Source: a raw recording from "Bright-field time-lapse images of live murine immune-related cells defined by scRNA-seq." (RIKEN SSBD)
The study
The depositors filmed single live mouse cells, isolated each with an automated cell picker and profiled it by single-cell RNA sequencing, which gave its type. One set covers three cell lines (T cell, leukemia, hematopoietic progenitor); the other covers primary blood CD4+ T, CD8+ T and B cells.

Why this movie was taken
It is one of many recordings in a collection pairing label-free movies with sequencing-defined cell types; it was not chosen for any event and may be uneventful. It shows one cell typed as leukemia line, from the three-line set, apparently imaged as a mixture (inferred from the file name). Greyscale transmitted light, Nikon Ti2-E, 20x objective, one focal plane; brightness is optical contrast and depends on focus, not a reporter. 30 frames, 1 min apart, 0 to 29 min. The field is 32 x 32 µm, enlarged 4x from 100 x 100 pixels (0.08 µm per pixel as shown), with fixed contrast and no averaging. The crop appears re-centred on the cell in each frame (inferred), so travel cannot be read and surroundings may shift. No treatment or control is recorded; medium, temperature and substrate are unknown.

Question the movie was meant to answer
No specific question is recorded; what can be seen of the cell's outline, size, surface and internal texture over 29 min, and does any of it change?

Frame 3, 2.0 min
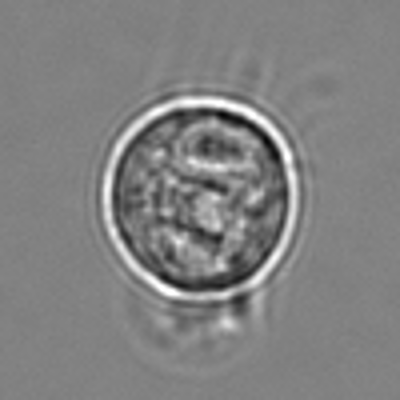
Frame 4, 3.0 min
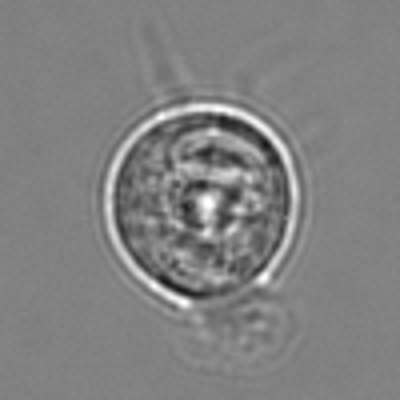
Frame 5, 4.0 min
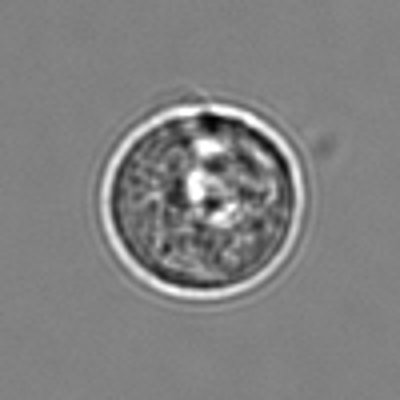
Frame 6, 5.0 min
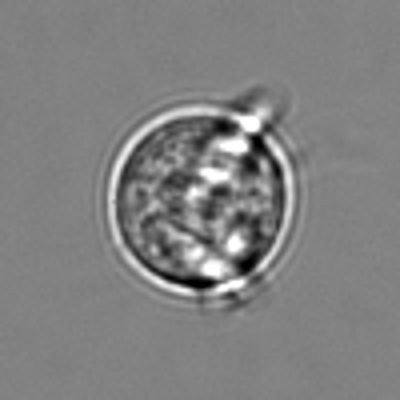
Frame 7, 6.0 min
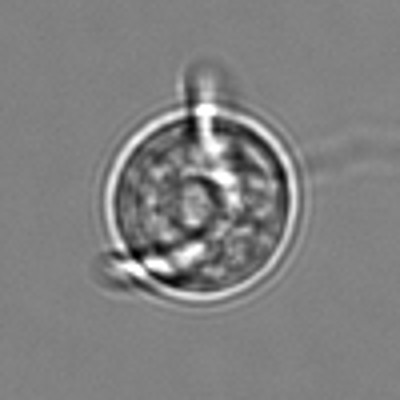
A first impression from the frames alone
Protrusion episodes may repeat a sequence: ribbed ruffle, then smooth rounded lobe, then closed rim within about 3 min. Seen: a ruffled projection at 1 min becomes a broad rounded fan by 2-3 min and is gone at 4 min. A ribbed fan at 12 min becomes a smooth pale lobe at 13 min and is gone at 14 min. At 12-13 min the lobe base covers the footprint of both the fan and its skirt. In each case the next visible activity includes the far side. Inference: ruffling may weaken or detach the cortex and store slack membrane, so a bleb follows at that site. The notes describe the second conversion but do not link it to the first. Counterexample: the fan at 19 min shrinks to a skirt without a lobe. The 2-3 min lobe is partly out of focus, so n is two at best.

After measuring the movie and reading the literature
Frilly cell protrusions that turn rounder, then vanish
In one round mouse leukaemia cell, two frilly protrusions looked rounder a minute or two later and were then gone; the order may be slightly commoner than chance in this cell, but the pictures cannot tell a thin waving sheet from a bubble-like bleb, nor show that one causes the other.

Two tests that would settle this cannot be run: optical sections or labels to tell a sheet from a bleb, and a perturbation to test cause. A test that could be run, the order of forms, came out partly against my first reading.

Seen. One nearly spherical leukaemia-line cell throws out and withdraws protrusions all round for 29 min. In two episodes a frilly form is followed at an overlapping site by a rounder one and is then gone: 1-3 min at the bottom pole, 12-13 min at lower left. Ribbing falls in both, 1.23-0.95-0.75 and 0.95-0.75. The first lobe is granular rather than smooth, and a smooth arc is already there at 1 min. The second lobe is centred 25-30 degrees from the fan but matches fan plus skirt.

Order. Strictly ribbed-to-smooth succession matches chance (2 versus 1.35 expected), but few events were available. Counting intermediate forms, which both claimed episodes need, forward succession is 7 versus 3.42 expected (p 0.036) or 5 versus 1.80 (p 0.022) by threshold; shuffling texture labels gives p 0.16 and 0.011. These tests are post hoc and include the two episodes that prompted them; three of the five counted events at the higher threshold show no obvious lobe. Loss of ribs as a ruffle ages or leaves focus would suffice.

Form. The 2-3 min lobe has a weak edge, like a sheet in plate8_63 and unlike thick lobes in plate16_19. I infer a thin sheet. Against this, a fit leaving out the lower sector shows the body shrinking from 7.63 to 7.46 um over 1-3 min and recovering. The 13 min lobe has an intermediate, in-focus edge, and the body shrinks by 0.31 um from 11 to 13 min; yet the body is as small at 5 and 7 min without a lobe. A bleb is possible there (1 event), not shown.

Repeats. The strict sequence appears in 0 of 5 other movies, a loose pair in 1 of 5. I claim nothing beyond this one cell.

Imaging. No averaging or projection was applied, and enlargement, re-centring or splicing could not make these attached structures. One focal plane and 1 min sampling could make a turning or defocused sheet look like a change of form, and could hide intermediate events.

Known. Free-standing sheets and rosettes are described in HL-60 leukaemia cells (PMC5614560); blebs and actin-rich sheets coexist or alternate in other cells (PMC2994655, PMC5010735, PMC4773234). The record mentions none of this. What remains new is a possible same-site order in two episodes of one cell; cortex weakening and membrane storage are untested.

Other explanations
1. Bleb after a ruffle: about 35% that the 13 min lobe is a bleb, about 15% for 2-3 min; about 10% that ruffling promotes it. For: hemispherical outline, broken rim at its base, body shrinkage in the same frame. Against: radius is as small or smaller at 5 and 7 min (7.22 and 7.26 um, against 7.29 at 13 min) without a lobe, and is unrelated to the protruding fraction over 30 frames (rho 0.07, p 0.72); no bright edge like thick lobes.
2. Ageing ruffles simply lose ribs as they flatten, fade or leave focus: about 50% as the account of the order. For: of the 5 threshold-7 broad transitions, 3 (6-7, 7-8, 27-28 min) have no obvious rounded lobe by eye. Against: not separately tested.
3. Pure chance succession in a locally persistent margin: about 35%. For: strict test null, one broad form p 0.16, tests post hoc, and the two discovery episodes are among the counted events. Against: 3 of 4 broad forms below 0.05, forward 5 and 7 against reverse 1 and 4.
4. Imaging or excerpt artefact creating the structures: under 5%; focus shaping their look: likely for 2-3 min.
(Accounts of form and of order overlap, so these do not sum to 100%.)

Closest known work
Nearest opened: PMC5614560 (passages), HL-60 leukaemia cells make free-standing thin (<0.75 um) actin sheets and rosettes that look amorphous in widefield; similar lamellae in fixed Jurkat. Same: sheet-like frilly protrusions in a leukaemic white cell. Differs: lattice light-sheet, human crawling cells, no ruffle-then-lobe order in the passages read. Left as new: only a possible order at one site, n = 2 episodes in one cell.
PMC8042924 (opened, passages): untemplated lamellar ruffles on Rac1 activation in RPE1; no bleb order in passages read.
PMC2994655 (opened, passages): zebrafish progenitors make blebs, lamellipodia and filopodia, proportions set by membrane-cortex attachment; not site order.
PMC5010735 (opened, passages): blebs and actin-rich protrusions in tumble and run phases; cell-level.
PMC7028084 (opened, passages): Arp3 knockdown shifts T cells from lamellipodia to blebs; genetic switch.
PMC4773234 (opened, passages): blebs combined with lamellipodia at the leading edge; no reported ruffle-first order in passages read.
PMC5532237 and PMC4807848 (not opened, abstracts only): blebs at concave regions; excess surface stored in bleb-like protrusions.

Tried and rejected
My first draft said the order was no commoner than chance; that rested on the strict class only, which misses both claimed episodes as whole sequences because the 2 and 12 min forms score intermediate (0.95). The broad class forced its withdrawal. Strict test power: 4 (threshold 5) or 3 (threshold 7) transitions were needed for p<=0.05, so its null result is weak. Four order tests were tried after seeing the data, without correction. Body radius as a bleb test: dips at 5 and 7 min without a lobe, so not specific. First edge measurement included interior texture; replaced. Lobe centres were hand-placed; other movies scored by eye, unblinded.

